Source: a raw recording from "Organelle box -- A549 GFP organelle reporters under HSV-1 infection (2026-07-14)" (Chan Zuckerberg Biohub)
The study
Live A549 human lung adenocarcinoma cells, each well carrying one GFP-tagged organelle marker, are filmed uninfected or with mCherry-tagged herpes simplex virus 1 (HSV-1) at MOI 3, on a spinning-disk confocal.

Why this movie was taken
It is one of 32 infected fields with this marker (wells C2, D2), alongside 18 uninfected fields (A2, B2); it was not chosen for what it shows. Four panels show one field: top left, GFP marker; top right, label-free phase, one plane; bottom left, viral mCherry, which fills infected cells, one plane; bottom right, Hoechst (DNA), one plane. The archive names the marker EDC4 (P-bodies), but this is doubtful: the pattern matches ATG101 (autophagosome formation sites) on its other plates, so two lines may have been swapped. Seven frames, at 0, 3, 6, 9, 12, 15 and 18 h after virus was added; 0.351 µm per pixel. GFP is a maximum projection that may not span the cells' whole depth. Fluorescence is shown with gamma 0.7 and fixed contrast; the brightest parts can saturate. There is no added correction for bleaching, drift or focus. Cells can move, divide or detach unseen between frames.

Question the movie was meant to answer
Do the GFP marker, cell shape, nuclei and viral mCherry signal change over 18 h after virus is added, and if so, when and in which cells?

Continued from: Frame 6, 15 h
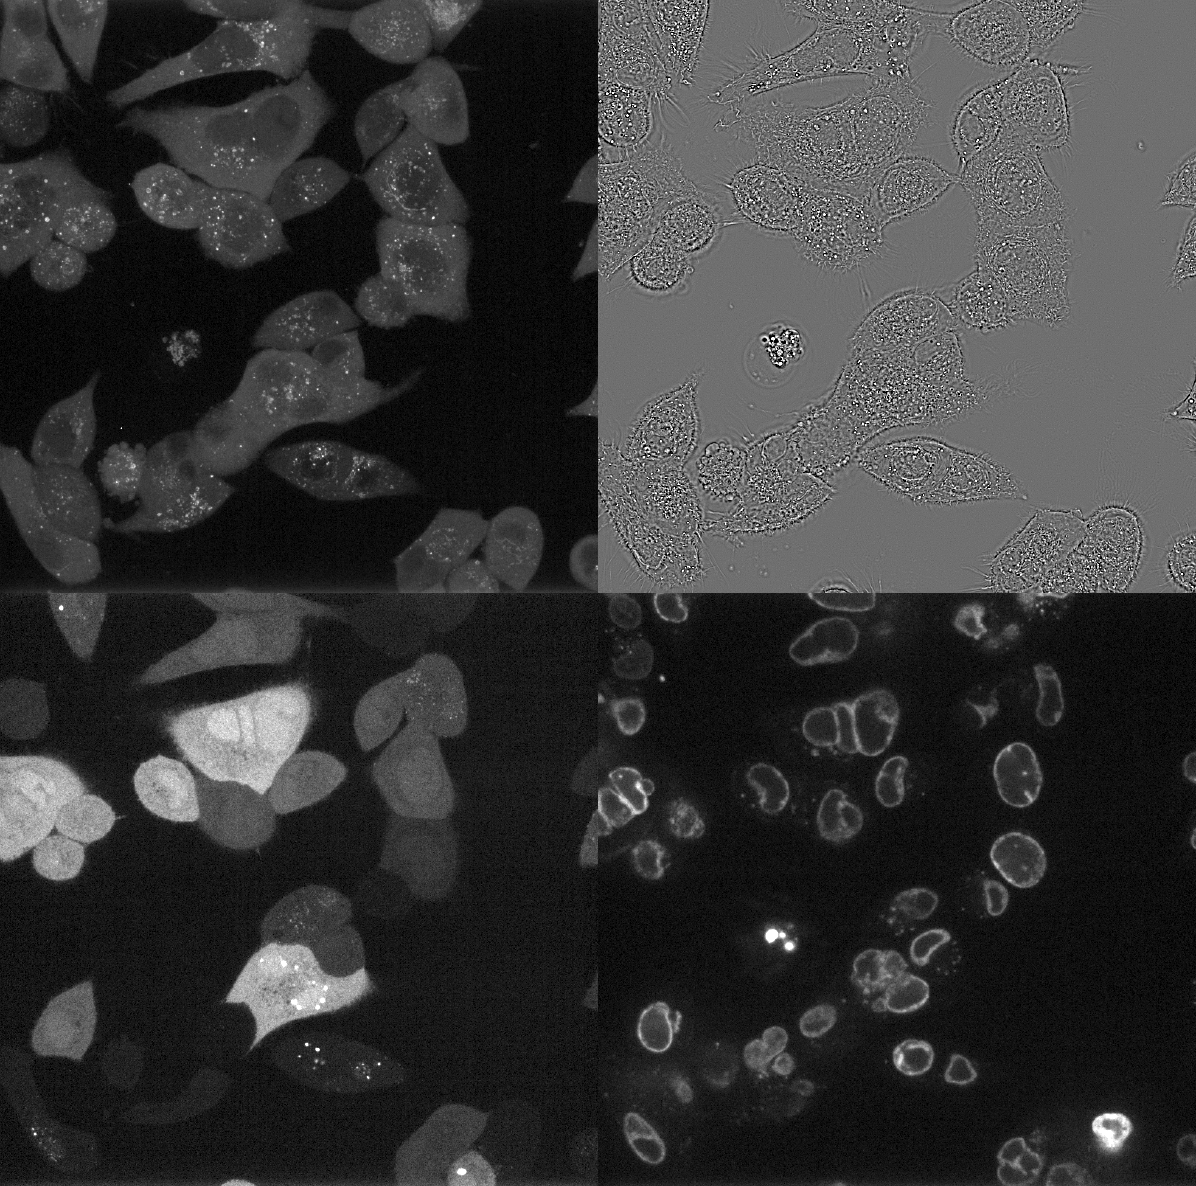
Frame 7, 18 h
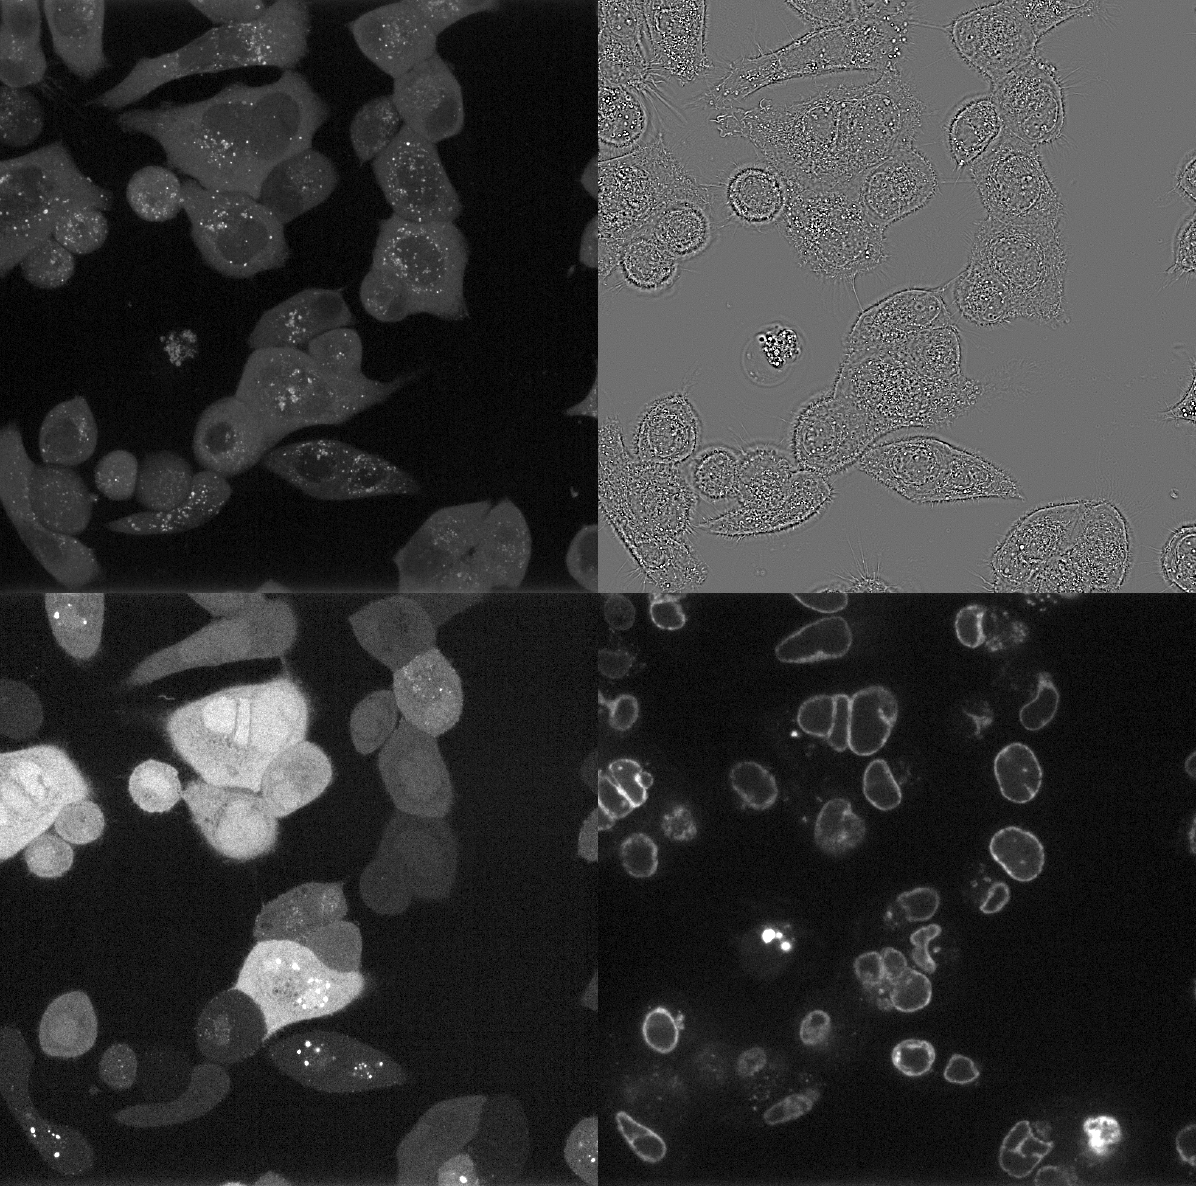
HSV-1 reporter output now diverges: it still climbs in late starters but has levelled off in some early cells. The formerly ringed cell has nearly tripled its mCherry in 3 h, approaching the syncytium's level, and its right-hand neighbour has about doubled, while the spindle, the lower-left cell and the right-hand pair have scarcely changed. Visible borders with the syncytium favour expression within each cell, but limited mixing through fusion is possible. The cell left of the triangular one has rounded and become faintly positive, leaving only about a tenth of the cell area negative.

The bright left neighbour has rounded into a sphere attached by one thin contact, probably through late loss of adhesion. The blebbed lower-left cell is now smooth, round and weakly mCherry-positive, so its blebbing has not led to visible disintegration.

Large mCherry puncta have enlarged in the doublet and appear in more cells. They still largely coincide with nuclei, which fits nuclear viral-protein assemblies or aggregates, though the tagged protein is unspecified.

GFP puncta persist in many infected cells, including the syncytium and doublet, at a density per cell area close to that of uninfected fields. By 18 h, infection has changed their arrangement cell by cell without abolishing them, and this cannot settle EDC4 versus ATG101.

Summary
HSV-1 takes over these A549 cells one at a time. In other work, it delivers its genome to the nucleus, builds replication compartments that push host chromatin aside, and spreads between cells or fuses them. Here no cell showed mCherry at 0 or 3 h. A few became faintly positive at 6 h, and the positive share of the cell area grew to about a third at 9 h, over half at 12 h, four fifths at 15 h and nine tenths at 18 h. The late starters may be slow first-round or secondary infections. DNA withdrew to nuclear rims in some positive cells at 6 h and in most by 15–18 h, consistent with replication compartments. The sheet retracted sharply between 3 and 6 h, including mCherry-negative cells. Two probable fusions occurred between 6 and 9 h, in the upper sheet and in the triangular cell, and several cells later rounded. One cell probably divided between 6 and 9 h, and its daughters became barely positive at 12 h. GFP puncta were rearranged but persisted to 18 h. The dying cell in the gap predates viral expression.

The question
Yes for mCherry, nuclei and shape; only partly for GFP. Expression begins in scattered cells at 6 h and reaches most by 15–18 h, while chromatin rims become widespread; they stay rare in three uninfected fields. Cell cover fell from 72% to 41% of the field and also fell in two other infected fields, whereas the three uninfected fields spread. Retraction therefore goes with virus exposure rather than imaging or ordinary motility, although it begins before many cells show mCherry. GFP puncta shift from juxtanuclear clusters to scattered, thread-like or regrouped patterns from 9–12 h. Their density per cell area ends close to uninfected values. The soluble GFP pool dims by about a fifth, which one uninfected field also shows, so no infection-specific loss is established. The movie cannot settle EDC4 versus ATG101.

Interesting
1. Chromatin rims do not scale with mCherry. The right-hand pair has emptied, thin-rimmed nuclei at 15 h, yet its mCherry levels off by 18 h far below the syncytium's, as late starters overtake it. Replication may advance while reporter output stays low, perhaps because of genome dose or host differences. Confidence is high for the plateau, low for the cause; ICP8 staining with single-cell mCherry measurement would test it.

2. Fusion appears selective. Two probable syncytia, each holding rimmed and unrimmed nuclei together at 9 h, share one mCherry pool, while other touching cells keep sharp mCherry steps through 15 h. Surface glycoprotein or receptor levels could decide which contacts fuse. Confidence is moderate for fusion, low for the cause; faster imaging with a membrane dye and gD-blocking antibody would test it.

3. The GFP protein forms long threads around nuclei at 12 h, in the ringed cell and one of the right-hand pair, and the ringed cell's network is gone by 15 h. Other infected fields show similar threads; ordinary-sized uninfected cells do not, though one giant uninfected cell has short filaments. Threads are unlike round P-bodies and could be protein on membrane tubules. Confidence is moderate that they go with infection, low about identity; staining for WIPI2, an ER marker and DCP1A would help.

4. Large mCherry puncta form in only some cells, and the strongest mostly overlie nuclei from 9 h, including in the weakly positive doublet. They could be nuclear viral assemblies or aggregates; lysosomes above or below the nucleus remain possible. Confidence is high that they exist, low about identity; z-stacks with lamin, LAMP1 and capsid staining would distinguish them.

